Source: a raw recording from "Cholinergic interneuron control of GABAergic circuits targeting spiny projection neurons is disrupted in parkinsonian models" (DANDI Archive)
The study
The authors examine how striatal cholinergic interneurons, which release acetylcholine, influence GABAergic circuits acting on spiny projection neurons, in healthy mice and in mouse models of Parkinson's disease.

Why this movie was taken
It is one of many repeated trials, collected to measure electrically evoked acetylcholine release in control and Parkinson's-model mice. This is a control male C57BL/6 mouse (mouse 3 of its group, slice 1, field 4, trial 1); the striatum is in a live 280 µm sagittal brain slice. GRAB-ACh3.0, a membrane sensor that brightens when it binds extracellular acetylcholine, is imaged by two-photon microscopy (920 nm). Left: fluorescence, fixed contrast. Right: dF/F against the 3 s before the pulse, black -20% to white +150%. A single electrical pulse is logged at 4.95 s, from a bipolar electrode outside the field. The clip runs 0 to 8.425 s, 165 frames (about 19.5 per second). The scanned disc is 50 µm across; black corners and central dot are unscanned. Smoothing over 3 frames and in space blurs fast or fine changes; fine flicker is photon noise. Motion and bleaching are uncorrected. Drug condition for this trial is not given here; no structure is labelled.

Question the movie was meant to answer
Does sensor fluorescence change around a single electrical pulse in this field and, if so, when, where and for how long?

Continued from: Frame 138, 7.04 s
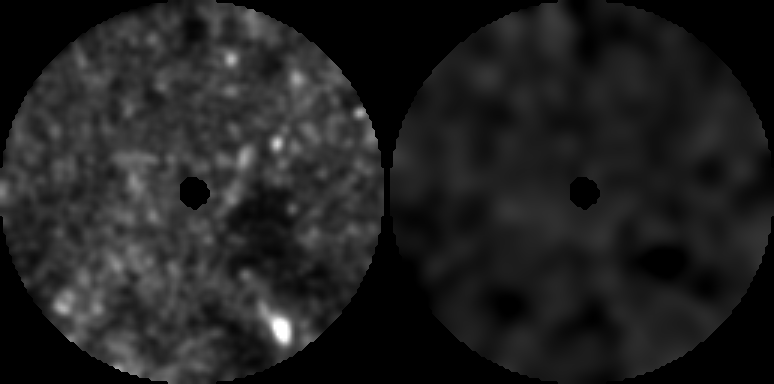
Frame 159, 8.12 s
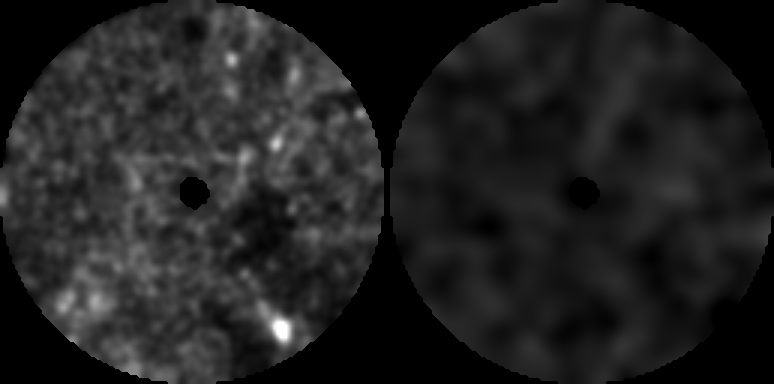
Acetylcholine remains at its resting balance for another second: dF/F averages just under 2% below its reference, still within the slow decline seen before the pulse, with no second field-wide rise up to about 3.2 s after the pulse. Apart from the response itself, lasting roughly 0.8 s, the sensor shows no delayed release and no sustained dip beyond that decline. A weak pause in cholinergic firing, or scattered spikes, would still be hidden.

The dark dF/F patch in the large gap at 7.04 s has shrunk by 7.19 s, and others appear in the same area from 7.76 s. Such recurrence fits noise where little sensor membrane lies, and not a local fall in acetylcholine. A faint radial dF/F streak at 8.12 s has no clear matching process or earlier build-up, so it is not evidence of release along a neurite. The oblique process and bright spots keep their places, so the return to baseline is unlikely to come from lasting drift.

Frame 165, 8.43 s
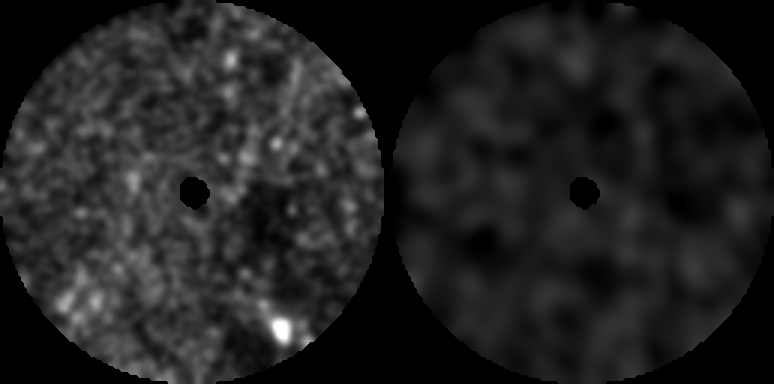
Acetylcholine in this patch stays at its resting balance to the end of the clip, about 3.5 s after the pulse, with no delayed field-wide release and no dip beyond the slow decline of about 2% that probably reflects bleaching. The radial dF/F streak of 8.12 s is lost by 8.22 s, so noise explains it. Stronger mottling at 8.43 s has no common direction, and probably reflects less averaging in the last smoothed frame, not renewed release.

Across this trial, one pulse was followed by a single field-wide rise that peaked within about 0.1 s, halved over the next 150-200 ms and lasted roughly 0.8 s. Its decline fits a single exponential with a time constant of about 0.22 s. Near-synchronous release from many cholinergic axons, then removal probably by acetylcholinesterase and diffusion, explains this best. The sensor's own kinetics prevent reading this as the lifetime of free acetylcholine. Without a drug comparison, the movie cannot show whether the pulse drove the axons directly or partly through other inputs, and a weak pause remains untested.

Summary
Cholinergic interneurons spread dense axons through the striatum, and acetylcholinesterase and diffusion limit how long their transmitter lasts. GRAB-ACh3.0 on nearby membranes reports acetylcholine binding, with a lag set by its own kinetics. From 0 to 4.83 s the patch stayed at rest: no field-wide rise occurred, while the signal drifted down by about 6-7%, probably through bleaching. Two brief local brightenings, at the rim at 0.72 s and within the field at 3.24 s, could be small spontaneous releases but are not separable from noise. Tonic acetylcholine could be hidden in the baseline.

Around the pulse, acetylcholine rose across nearly all the neuropil, first visible at 4.88 s, filling the field by 4.98 s and peaking at 5.03 s, at roughly 65-90% dF/F. Many axons releasing nearly together explains this better than diffusion from one source. The apparent early, centre-first start probably reflects frame smoothing and scan order: other fields of the study start the same way. The centre began to fall at 5.03 s and the whole field by 5.09 s; the signal halved over 150-200 ms and reached rest by about 5.75-5.96 s. Transmitter removal, followed by sensor emptying, fits this. No second field-wide rise, and no dip beyond the slow decline, followed through 8.43 s.

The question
Yes: sensor fluorescence rises around the pulse, and this movie answers when, broadly where and how long clearly for this trial. Frames at 4.88-5.03 s show the rise and peak, 5.09-5.60 s the decline, and 5.96-8.43 s the return to rest. The response fills the neuropil but is weak in the large dark gap, and lasts roughly 0.8 s. Exact onset is only partly resolved because smoothing spans the logged 4.95 s. Local hotspots and a weak pause in firing remain unresolved. One trial without a stated drug condition cannot show how the axons were recruited, or how Parkinson's-model tissue differs.

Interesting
1. The decay is close to a single exponential with a time constant of about 0.22 s; two other control fields, one from this mouse, give about 0.23 s. The sensor must therefore empty at least this fast here, but how much of the time is its own unbinding is unknown. A compound that inhibits acetylcholinesterase prolongs such signals in other striatal slices (PMC13449880), while one model gives diffusion the larger part near release sites (PMC8878708). Confidence is high for the rate, low for its cause. Fit unsmoothed trials, with and without an acetylcholinesterase inhibitor, and measure sensor off-kinetics at the same temperature.

2. The brightest resting spot, next to the large dark gap, rises only about 13% dF/F when the field is near 60%, and a second bright spot, beyond the oblique process, gains about 15% while that process gains 70-80%. Such spots may be autofluorescent lipofuscin or sensor held inside a cell. Confidence is moderate, because spatial smoothing mixes neighbours and the brightest spot is clipped in the fluorescence panel. Check emission spectrum, unlabelled tissue and the response to saturating acetylcholine.

3. Neuropil on all sides responds similarly, without lasting hotspots. Release sites may be dense enough, or acetylcholine may spread far enough, to reach most membranes here. Confidence is low for the mechanism. Average unsmoothed trials, normalise to saturating acetylcholine, and compare with labelled cholinergic axons at weaker stimulation.

